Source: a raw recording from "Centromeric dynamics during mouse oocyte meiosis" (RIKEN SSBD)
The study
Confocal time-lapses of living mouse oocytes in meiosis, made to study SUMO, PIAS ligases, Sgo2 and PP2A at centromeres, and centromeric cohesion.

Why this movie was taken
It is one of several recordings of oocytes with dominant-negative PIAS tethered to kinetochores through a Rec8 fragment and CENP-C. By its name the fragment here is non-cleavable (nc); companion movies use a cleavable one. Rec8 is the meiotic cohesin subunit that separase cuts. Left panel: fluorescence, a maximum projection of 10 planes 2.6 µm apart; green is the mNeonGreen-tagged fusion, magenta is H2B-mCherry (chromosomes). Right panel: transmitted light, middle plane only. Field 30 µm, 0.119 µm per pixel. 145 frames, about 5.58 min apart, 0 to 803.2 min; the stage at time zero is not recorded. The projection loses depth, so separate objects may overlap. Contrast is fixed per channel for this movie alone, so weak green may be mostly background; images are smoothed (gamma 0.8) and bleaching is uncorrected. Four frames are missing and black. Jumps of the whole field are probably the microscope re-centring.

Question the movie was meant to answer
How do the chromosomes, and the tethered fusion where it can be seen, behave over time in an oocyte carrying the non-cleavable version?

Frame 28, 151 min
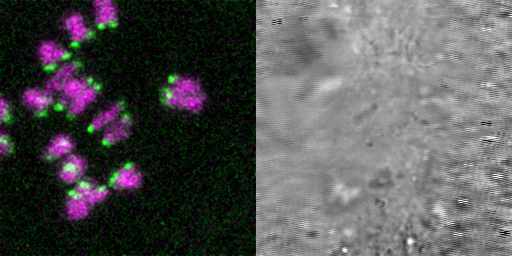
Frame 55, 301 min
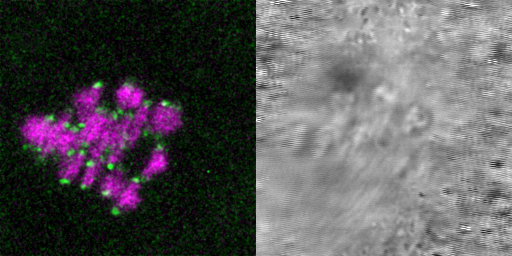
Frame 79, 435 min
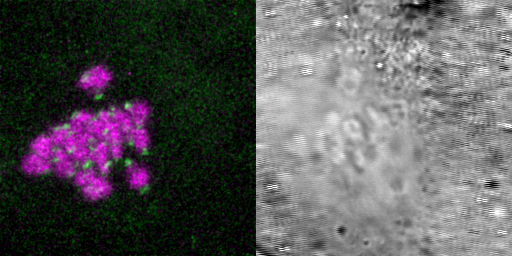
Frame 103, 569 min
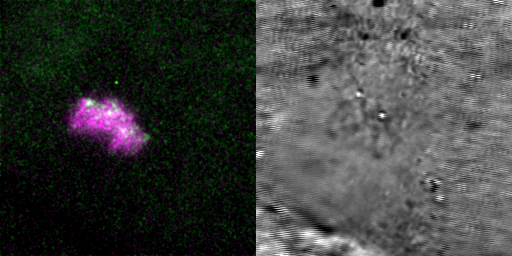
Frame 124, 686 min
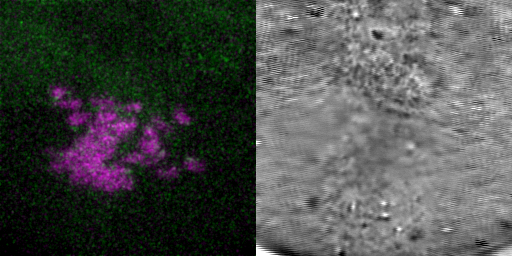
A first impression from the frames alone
The bivalent group may be viewed partly along the spindle axis, so the outlier may be less misaligned than it looks. Seen: at 413 min many bodies are resolved, at 435 min the group is packed, and at 457, 480 and 502 min it opens into a disc-like field of well-separated bodies, roughly 15 µm across, with many mNeonGreen foci over the bodies rather than at outer ends. The outlier then sits like one more rim member. By 524 min the sets separate in the image plane. Inference: the spindle may tilt or rock in depth and then turn into the image plane near anaphase. This would make the outlier's gap partly a distance across the plate, weakening the reading that anaphase began with an unaligned chromosome. Some inner rods still point along the later division axis, so a loose, non-planar arrangement is also possible.

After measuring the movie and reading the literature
Tilting division machinery blurs how misplaced one chromosome is
In this one mouse egg cell the chromosome plate probably turned partly face-on to the camera before the first division, so the flat movie cannot say how far one outlying chromosome lay from the plate; that chromosome already stood apart in some frames before the turn, so the turn may not explain it away.

The test that would settle this, 3D kinetochore pairs from the 10 planes, cannot be run: only maximum projections exist here. The projection could itself create the outlier's gap, hide an axial one, or overlap separate bodies. Every depth statement below is inference from one oocyte.

In meiosis I, bivalents seen side-on are rods with green foci at their tips; seen along the spindle they are round bodies with foci on top. In frames 48-68 H2B at foci is 0.45 of the local maximum (random points 0.46); in 82-93 it is 0.68 (random 0.48), above the whole earlier range in 12 of 12 frames. Bodies look shorter, and at frame 95 the sets separate in the image plane. The change starts near frame 70, earlier than reported, and rocks. I read it as partial tilt, about 85%. Against this, hull area does not grow, rods persist at 84-86 and 90, transmitted light gives face-on-like contrast in only 4 of 12 frames, and the foci measure scores 0.82 in an L18 frame with long rods. By eye 4 of 5 other movies open before anaphase; the measure separates open from side-on without overlap in one of them, L44. The cause of a turn is untested.

The outlier's case is weaker and even. By radius it is rank 1 in 9 and rank 2 in 3 of 12 frames, with another body often nearly as far out; by nearest-neighbour distance it is the most isolated in 12 of 12. In 3 of 12 it was not segmented separately. Before the tilt it was the most isolated body in 3 of 5 frames (65, 66, 68), and 4.4-5.6 um from the group centre along the estimated rod axis in the 4 frames measured. Yet it was never the most axially displaced body there, and led in only 1 of 4 after slope correction, on an axis of low coherence. So the refuting condition is neither met nor excluded, and it names a later time. About 50% that the outlier was better aligned at 435-513 min than it looks.

The record mentions no tilt, and the source paper was not found. The nearest paper opened, PMC6168559, measures only spindles lying in the horizontal plane; anaphase I despite rare misaligned bivalents is already described (PMC3898714). What is left is a caution about this movie: it does not measure axial misalignment at anaphase, in either direction.

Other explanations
For the outlier: 1. really off the plate along the axis up to anaphase (about 40%). For: apart in 3 of 5 near side-on frames; largest nearest-neighbour distance in 12 of 12 frames of 82-93; at frame 66 its foci seem to be on one side, by eye only. Against: axial rank only 2-3 in 64-68 and 3-4 in 60-63; a mainly lateral offset fits a separation that persists as the view opens; it may have moved after 68. The remaining 10% is a mixed or changing position.
For the opened field: 2. loose, non-planar arrangement without tilt (about 13%). For: hull area does not grow; rods persist; coherence is low; an open ring also occurs in L28 at frames 30-42 with foci scores 0.38-0.49, so an open layout alone does not prove tilt. Against: foci position 0.68 against 0.48 random; L44 shows a clean shift.
3. Bleaching or weaker green (about 2%). Against: foci per frame fall only from 29-39 to 26-31, the shift is positional, and L5 goes 0.66, 0.50, 0.64, though its early open phase may be prometaphase.
4. Recentring or spliced frames: judged not to explain a changed focus-body relation; not separately tested.

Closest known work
Nearest: PMC6168559 (opened, passages), mouse oocyte MI spindles. Same: spindle measurements restricted to spindles lying and staying in the horizontal plane; orientation at anaphase onset classified. Differs: spindle size and migration, not bivalent alignment. Left as new: only that this caution applies to this oocyte.
PMC3898714 (opened, passages): states that the first meiotic division is unaffected by rare misaligned bivalents and cites earlier papers (Gui and Homer 2012, Sebestova 2012, not opened). Differs: no projection analysis in the passages read.
PMC3220673 (opened, one passage): argues that a single bivalent in split oocytes keeps the checkpoint active; bears on tolerance of an unaligned bivalent.
PMC8448345 (opened, passages): spindle rotation in meiosis II on activation; differs in stage.
PMC7253481, PMC8013787, PMC8629431, PMC3816256 (not opened; search results only): context.

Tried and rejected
Rod axis by structure tensor: coherence 0.10-0.25 in 78-93 and 0.20-0.30 in 64-68, so axial values are estimates in both. Topmost small component as outlier: swapped objects in several frames before 82; replaced by backward tracking from 93, less sure before frame 65. Group shape ratio as tilt: 0.48-0.79 in 50-68, 0.75-0.90 in 82-93, but already 0.94 in packed frame 78. Transmitted-light defocus as depth: outlier and a body on the opposite rim both look like rings at frame 82, which does not show a simple tilt; registration unstable. Body length to tilt angle: blur and width leave it unconstrained. Fate of the outlier at anaphase: the field jumps between 93 and 95; a body between the sets at 95 cannot be linked to it.

